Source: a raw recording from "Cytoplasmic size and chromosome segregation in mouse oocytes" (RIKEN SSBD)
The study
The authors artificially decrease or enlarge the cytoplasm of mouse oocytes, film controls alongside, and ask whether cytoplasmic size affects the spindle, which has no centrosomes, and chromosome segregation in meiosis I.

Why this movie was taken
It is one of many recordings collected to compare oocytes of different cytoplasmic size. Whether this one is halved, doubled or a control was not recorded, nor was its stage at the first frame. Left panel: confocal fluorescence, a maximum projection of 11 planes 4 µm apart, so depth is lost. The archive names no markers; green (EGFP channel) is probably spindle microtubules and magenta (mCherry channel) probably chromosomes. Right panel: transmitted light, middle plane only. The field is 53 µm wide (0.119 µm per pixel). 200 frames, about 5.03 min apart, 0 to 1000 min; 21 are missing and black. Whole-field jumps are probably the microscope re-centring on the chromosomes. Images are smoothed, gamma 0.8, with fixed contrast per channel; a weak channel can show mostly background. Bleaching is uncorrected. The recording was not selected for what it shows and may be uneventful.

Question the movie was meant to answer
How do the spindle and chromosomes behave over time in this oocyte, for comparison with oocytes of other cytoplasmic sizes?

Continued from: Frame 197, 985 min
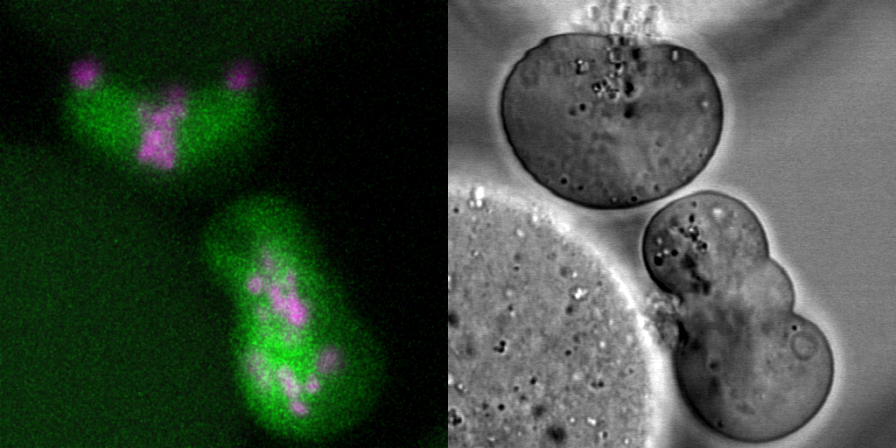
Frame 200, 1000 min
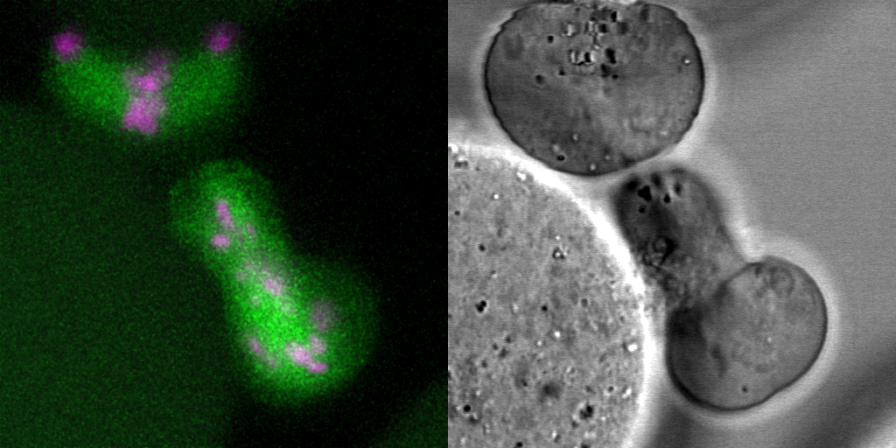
The lower small cell, probably a polar body, is spreading its chromosomes along its length instead of separating two matched sets. At 985 min they formed two clusters near the waist. By 990 min one had drawn out into a file through the neck, and by 1000 min two bodies lie well inside the granule-rich lobe, so the earlier view of that end as lacking chromatin no longer holds. Chromosomes now span about 22 µm rather than 19 µm, with several still strung between the lobes and presumed microtubules continuous across the neck. Poleward pulling on individual chromosomes could do this, but the granule-rich lobe blurs and the middle bulge is lost as the cell tilts, so rolling contributes. A sharp notch between lobes suggests a deep constriction, yet completed cleavage is unproven.

The upper cell's arched spindle keeps its unsplit band and two polar strays. Its cortex becomes finely scalloped by 1000 min, perhaps from ruffling or slight shrinkage. Recording ends with no convincing anaphase in either small cell.

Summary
The mouse oocyte began in prophase I arrest with an intact nucleus (0 min). By 15 min the nuclear envelope had broken down, presumably through Cdk1 activation. Presumed microtubules appeared among the chromosomes by 45–65 min. Scattered, probably stretched bivalents congressed into a band between 191 and 256 min, flanked by microtubules, with no centrosomes expected in this cell type. The oocyte held this plate through 482 min, probably while attachments matured and the spindle checkpoint delayed APC/C. Anaphase I had begun by 487 min, and a first polar body was protruding by 497 min, with the chromosome sets about 25 µm apart.

The same oocyte stayed in view through 513 min, when its central spindle was pinched, then left the field as the view shifted to brighter neighbours. A neighbouring oocyte carried a bipolar spindle at 518–553 min, probably of meiosis II. Two small cells, probably polar bodies, then stayed M-phase-like to 1000 min. One kept an unsplit chromosome band with polar strays; the other reshuffled its chromosomes around a lopsided microtubule array and was deeply lobed by the end. Neither showed convincing anaphase.

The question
Largely for this oocyte's meiosis I, but not for the effect of size. Frames from 0 to 513 min show nuclear breakdown by 15 min, prometaphase at 131 min, a ragged plate by 256 min that tightened by 382 min, anaphase onset between 482 and 487 min, just under 8 h after breakdown, and polar body protrusion by 497 min. Published timing for mouse oocytes is anaphase and extrusion at 7–9 h [PMC6168559]. The spindle axis turned repeatedly, swinging 25–35° just before anaphase. The centre of the chromosomes came closer to the nearest mid-plane cortex, from about 20 µm at 55–100 min to 13 µm by 256 min and 11 µm by 482 min, so approach before anaphase was modest, and tilt or focus may contribute. The sets parted with no visible laggard, but accuracy cannot be judged without chromosome counts, and completion of cleavage was not seen. Later frames show other cells. Because the size class is unknown, this recording alone cannot show whether cytoplasmic size matters.

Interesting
First, the upper small cell has chromosomes stranded towards both spindle ends at 744–819 min and again at 955–1000 min, while its band stays unsplit. They may lack attachment to both poles and keep the checkpoint active. I am confident of the strays, less of the cause. Cold-stable microtubule and Mad2 staining, plus Mps1 inhibition, would test this.

Second, the lower small cell concentrates presumed microtubules at one end (613–869 min), then nearer its chromosomes by 905 min. This could be a dominant pole that later redistributes. Confidence is moderate, because the cell tips end-on just then. Pericentrin and EB3 imaging in an immobilised cell would show where microtubules start.

Third, that cell is deeply lobed at 965–1000 min, with chromosomes strung through its neck and no anaphase. An indentation between its chromosome groups at 839–869 min may have been the start, before the cell tipped and hid it. Contraction may be uncoupled from segregation. The shape is clear, but when it formed and whether the neck is open are not. Myosin imaging, a ROCK inhibitor and dye bleaching across the neck would test this.

